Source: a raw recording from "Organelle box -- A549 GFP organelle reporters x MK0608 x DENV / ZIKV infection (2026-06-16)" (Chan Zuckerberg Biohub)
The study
Live A549 human lung adenocarcinoma cells, each well with one GFP organelle marker and one mCherry virus reporter, are left uninfected or infected with dengue or Zika virus, with MK-0608 (an inhibitor of viral genome replication) or DMSO vehicle.

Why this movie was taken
It is one of 8 fields from well B5, uninfected with 30 µM MK-0608, a drug-only control for the Zika wells; fields may overlap. Nobody chose it for what it shows. Top left: GFP-TOMM20 (mitochondrial outer membrane), maximum projection that may not span the whole cell depth. Top right: label-free phase, one plane. Bottom left: mCherry pAL17, a ZIKV translocation sensor; from general knowledge, such sensors are anchored in the endoplasmic reticulum and enter the nucleus once viral protease cuts them. Bottom right: merge, GFP green, mCherry magenta. Spinning-disk confocal, 0.353 µm per pixel. Only 4 frames, at 0, 6, 12 and 18 h after the first, so cells can move, divide or detach unseen. Contrast is fixed, gamma 0.7; bright parts can saturate. Bleaching, drift and focus are uncorrected.

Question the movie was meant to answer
Without virus but with MK-0608, what do the mitochondria, the sensor's location and the cells look like over 18 h, and does anything change?

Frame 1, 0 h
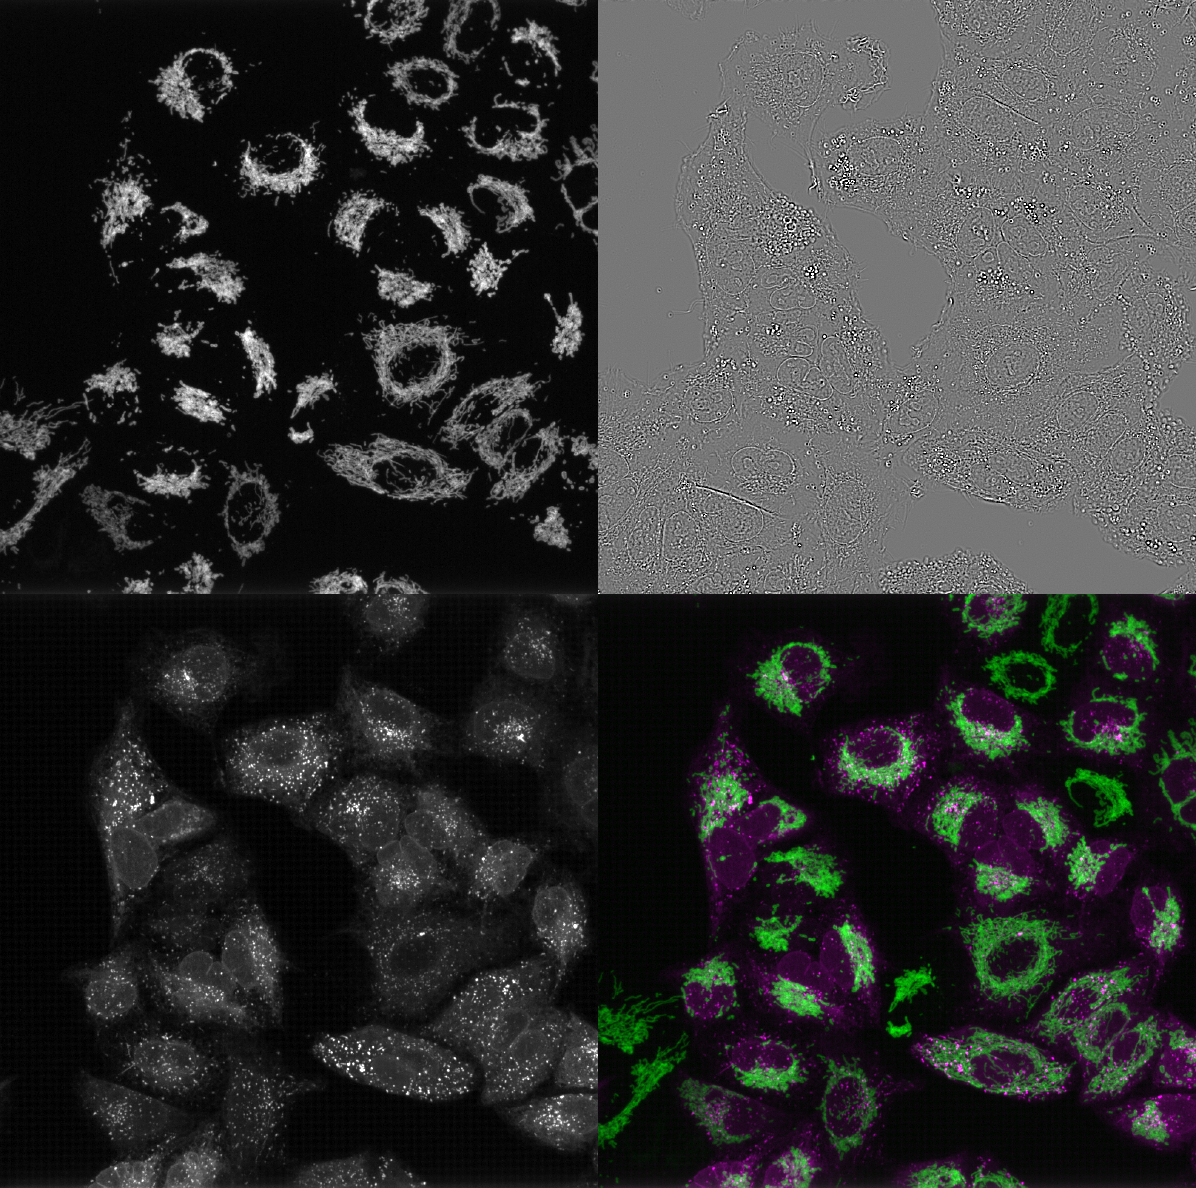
These A549 epithelial cells carry two reporters: GFP-TOMM20 marks the mitochondrial outer membrane, and the pAL17 sensor should sit on the ER until a Zika protease cuts it and its mCherry part moves into the nucleus, as a similar ER-anchored reporter does [PMC9640912]. No virus is present, so the sensor's behaviour here is its background. MK-0608 is a nucleoside analogue that blocks viral RNA synthesis; an analogue sharing its 2'-C-methyl group can stall the mitochondrial RNA polymerase in vitro [PMC3499576], so mitochondria are a sensible place to look for off-target effects.

At this first time point the cells look healthy, spread flat in a patchy sheet with nucleoli visible in phase. Most nuclei are smooth ovals, but several cells beside the central gap have lobed nuclei. Their mitochondria cluster around the nucleus, as a one-sided cap in many cells and a full ring in others. Large flat cells hold long, threadlike networks, while compact cells have denser, shorter-looking ones, partly because a projection stacks them.

Sensor level varies widely, and some cells with mitochondria show almost none. It appears as cytoplasmic haze plus bright puncta, probably lysosomes, where mCherry resists degradation. Thin rims outline many nuclei, as expected for a pool in the nuclear envelope, which is continuous with the ER. Some nuclei are darker than their cytoplasm, but several are as bright or brighter, so nuclear mCherry alone cannot mean infection; leak, or cleavage by host proteases, could explain it.

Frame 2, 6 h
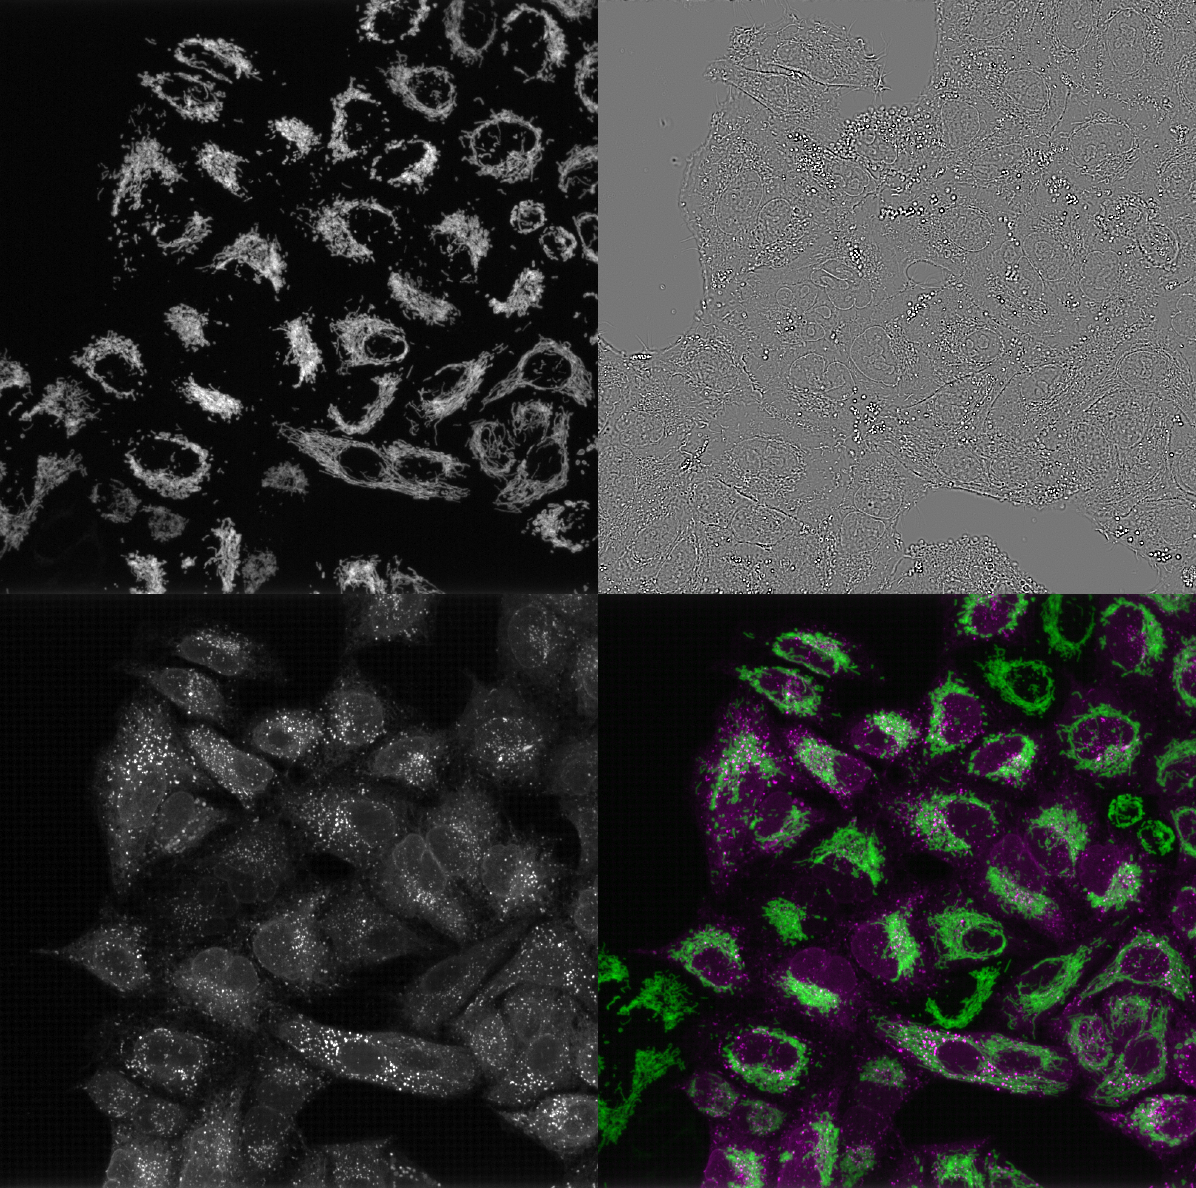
The drugged cells keep spreading and appear to keep dividing. Bare substrate falls from about 23% to 15% of the field: they have closed most of the central gap in the sheet and narrowed the one below it by about a quarter, by migration, spreading, added cells or some mix. Several cells now sit as matched pairs where one was before: two at the upper edge, two small compact rings of mitochondria near the right side that look like recent daughters and carry almost no sensor, and dim-TOMM20 pairs at lower left. The long, puncta-rich cell now has two nuclei within its mitochondrial network, so it is either two daughters or binucleate. No mitosis was caught, so division is inferred, but cell cycling seems not to be blocked.

Mitochondria remain threadlike and perinuclear, with no widespread fragmentation or swelling, though shape alone cannot rule out impaired respiration.

The sensor still varies between cells as haze, puncta and nuclear rims. There is no general shift into nuclei.

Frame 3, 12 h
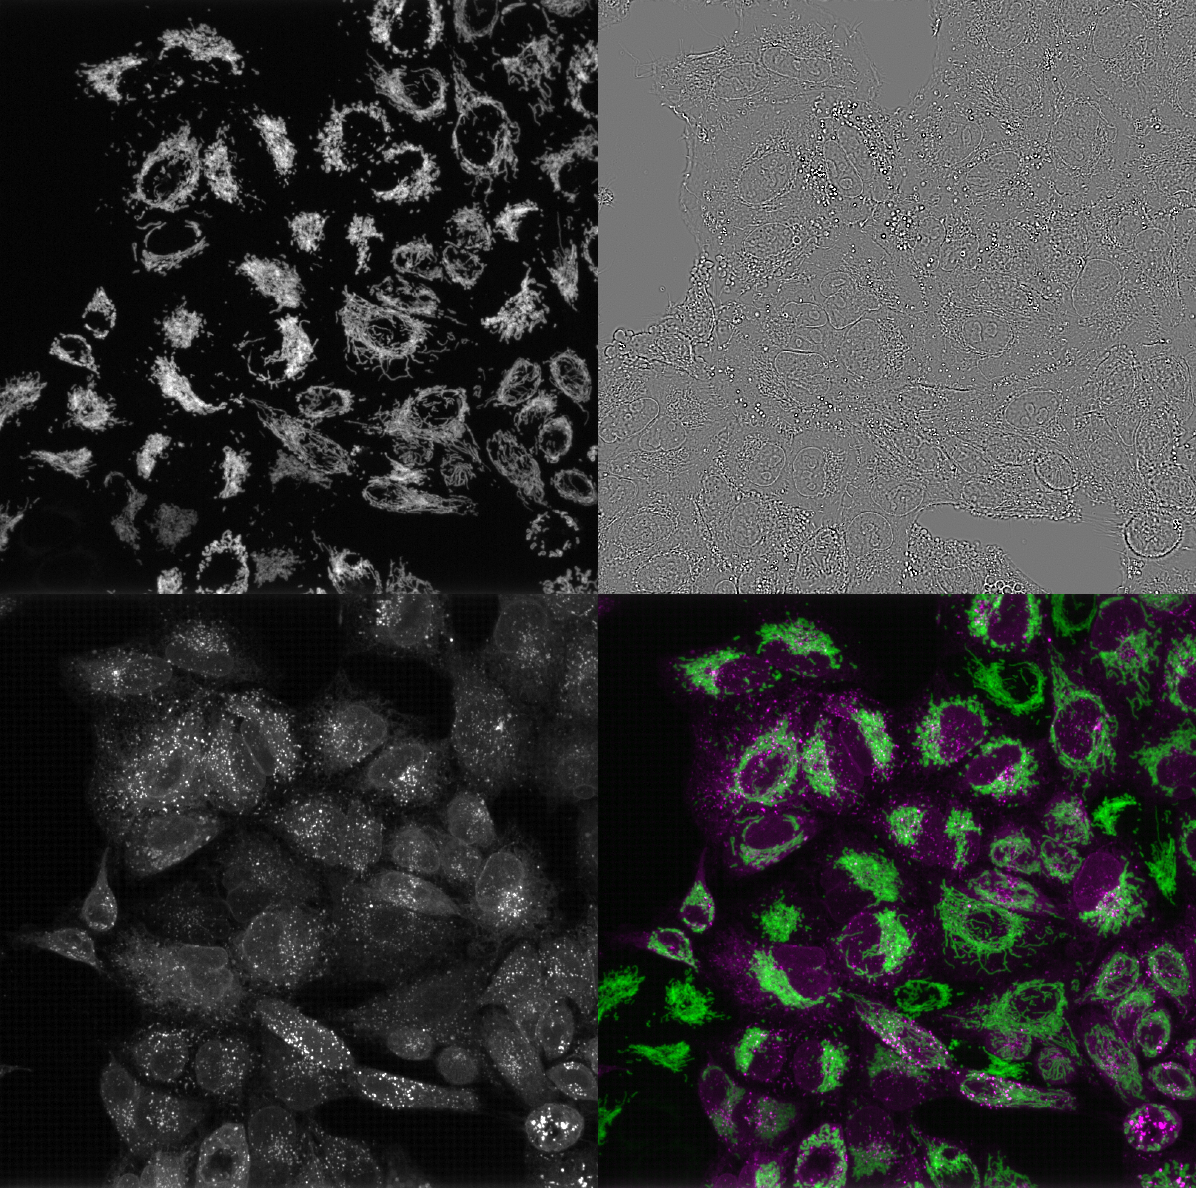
The culture is still proliferating with MK-0608 present. The long, puncta-rich cell that held two nuclei at 6 h is now two elongated cells, each with its own mitochondrial network and inherited-looking bright puncta, so it was most likely a late-separating daughter pair rather than a stable binucleate cell. Two small cells at the left margin and a pair at lower left also look like new daughters, as do two compact, rounded cells above the lower gap. Beside that gap, one cell has rounded to about 20 µm across, with short mitochondria around its periphery, sensor puncta gathered around a small sensor-poor centre, and fine fibres still reaching the substrate. It is probably in mitosis, when Cdk1 drives mitochondria to fragment [PMC7998912] and retraction fibres keep the rounded cell anchored; early death is less likely but not excluded.

Most flat cells keep threadlike mitochondria, including a wide network in a central cell. A few upper cells, and one at the lower edge with a sensor-dark core, hold blunter, shorter ones. The lower gap has narrowed further, though the sheet still has open edges at the left and top.

The sensor shows no general nuclear shift. Several small cells are bright throughout, nucleus included, perhaps from soluble mCherry or simply from being thicker.

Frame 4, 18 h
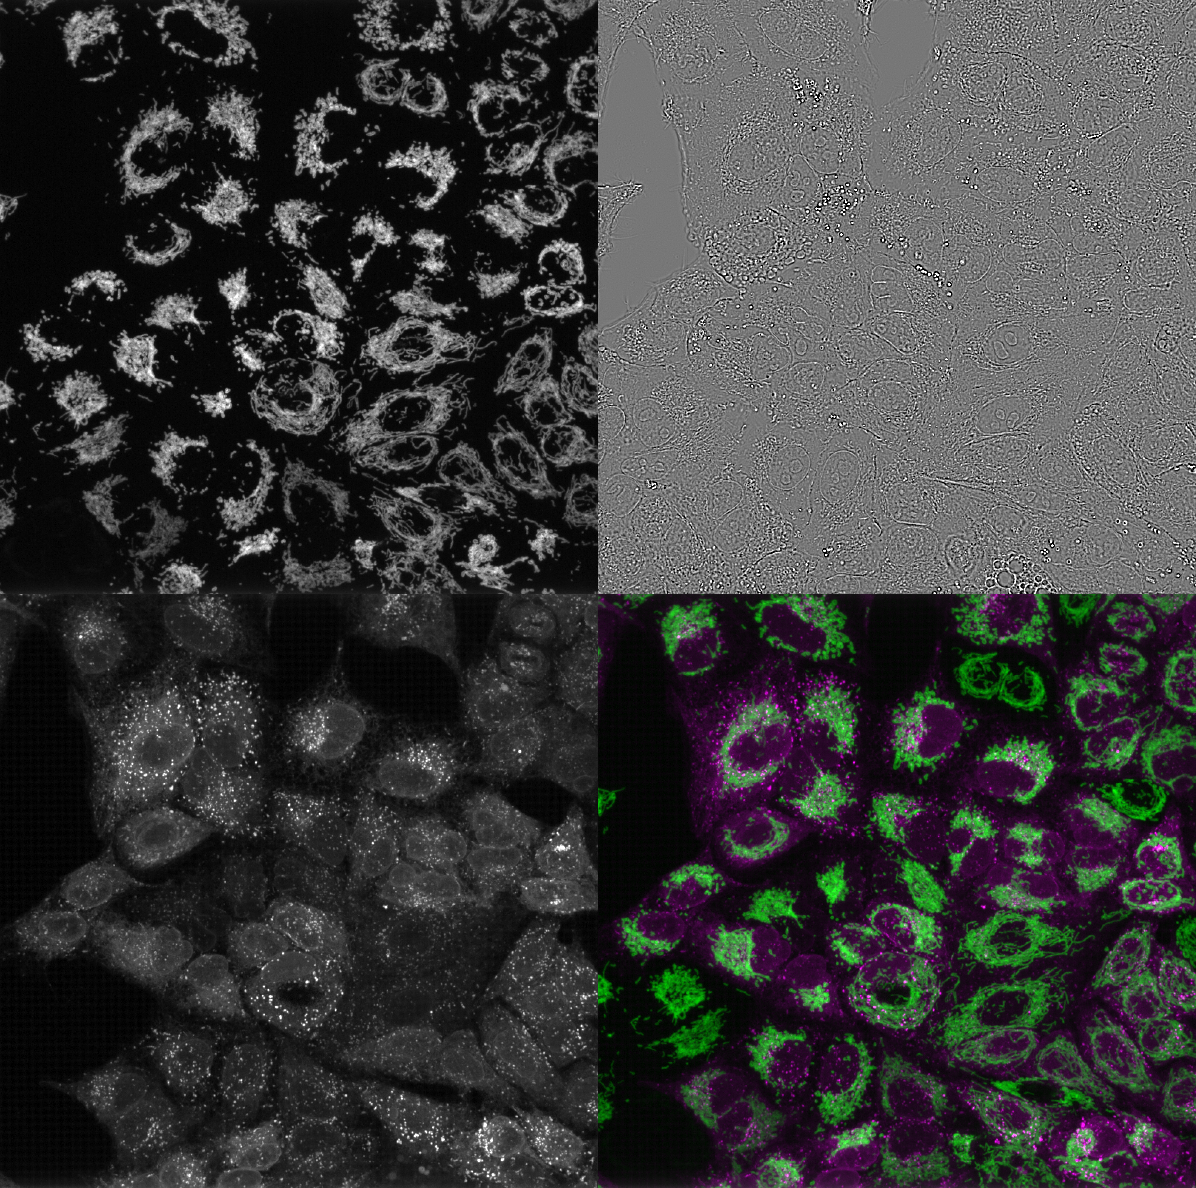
The drugged cells keep filling the sheet at 18 h, and new pairs suggest they are still dividing. The lower gap has closed, and only about 6% of the field, at the left and top edges, is still bare. Where the rounded cell sat at 12 h, two compact, puncta-rich cells now lie nearby, so mitosis looks likelier than death, though lineage across 6 h is uncertain. Near the top, a sensor-poor cell with a single mitochondrial ring at 12 h is now apparently a touching pair with matching rings. A pair at the right margin and two small cells at upper right also look like daughters; the small left-margin pair has spread.

One central, puncta-rich cell surrounds a core almost empty of sensor, far darker than ordinary nuclei here. The core has its own dense mitochondria and lies within a nucleus-like outline in phase, while a smooth crescent, probably the outer cell's nucleus, is pressed to one side. A small sensor-poor cell lay beside this place at 12 h, so the core is probably that cell, overlapped or engulfed (entosis); a crescent-shaped outer nucleus is typical of entosis [PMC10907354].

Mitochondria remain long and threadlike in flat cells toward the lower right. Several upper and left cells hold shorter, blunter ones, some of which were already blunt at 12 h. The change is small and local, and could reflect recent division, crowding, imaging stress or a drug effect.

The sensor still shows haze, puncta and nuclear rims, with some nuclei matching their cytoplasm. Overall, 18 h brought no general nuclear shift or widespread death, so scattered nuclear signal is the uninfected background.

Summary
These A549 cells carry TOMM20 on their mitochondria and a pAL17 sensor expected to stay on the ER unless a Zika protease cuts it. With no virus, the sensor shows its background state, and MK-0608 has only host targets to act on. At 0 h the cells formed a patchy sheet with perinuclear mitochondria, and the sensor appeared as haze, puncta and nuclear rims, at very different levels from cell to cell. By 6 h they had closed most of the central gap, and matched pairs suggested division. One long, puncta-rich cell held two nuclei at 6 h and was apparently two cells by 12 h. At 12 h a cell rounded up beside the lower gap. By 18 h that gap had closed and two compact, puncta-rich cells lay nearby, so mitosis is likely but not proven. Bare substrate fell from about 23% to 6% of the field. Mitochondria stayed threadlike in many cells, while some upper and left cells held shorter, blunter ones by 12 to 18 h. The sensor showed no general move into nuclei.

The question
The movie answers this partly. All four frames show mostly spread, attached cells with perinuclear mitochondria and a sensor in haze, puncta and nuclear rims. Some nuclei match or exceed their cytoplasm from 0 h onward, so weak nuclear signal in single cells is background here, and infection calls need a threshold. A Zika-infected vehicle field shows many strongly and evenly filled nuclei at 12 and 18 h; no frame here does. The clear change is a fuller sheet, from spreading, migration and probable division; an uninfected DMSO field and another drugged field also filled. Mitochondrial shortening is local: across the whole field the share of short pieces stays near 15% (0 versus 18 h). The DMSO field drifts by a similar small amount, from about 12% to 14%, while the infected field rises from about 16% to 19%. Single fields show no clear drug effect, but cannot exclude a small one or slowed growth, and TOMM20 shape does not report respiration. Divisions and deaths between frames were missed.

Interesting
1. Mitochondrial shape seems to run in neighbourhoods. Lower-right cells have the fewest short pieces at every time point, while many upper and left cells have denser caps, some blunter from 12 h. Related cells may share a metabolic state, or flatter cells may simply resolve better. I am moderately sure of the pattern, not the cause. Frequent imaging with lineage tracking, z-stacks and a membrane-potential dye would test it.

2. Bright sensor puncta apparently pass through division: both cells derived from the long, puncta-rich cell carry them at 12 h. If these are lysosomes holding degradation-resistant mCherry, daughters would inherit old signal that does not report current sensor. I am fairly sure of the inheritance and unsure of the identity. LysoTracker or LAMP1 staining, and a sensor pulse-chase, would test it.

3. At 18 h one central, puncta-rich cell surrounds a sensor-dark core with its own dense mitochondria, while a smooth, nucleus-like crescent is pressed to one side. A sensor-poor cell lay beside that place at 12 h, so it has probably been overlapped or engulfed (entosis). I am moderately sure the core is a second cell and unsure whether it lies inside. Its darkness should not be scored as a sensor-excluding nucleus. A z-stack with DNA and membrane dyes would decide.

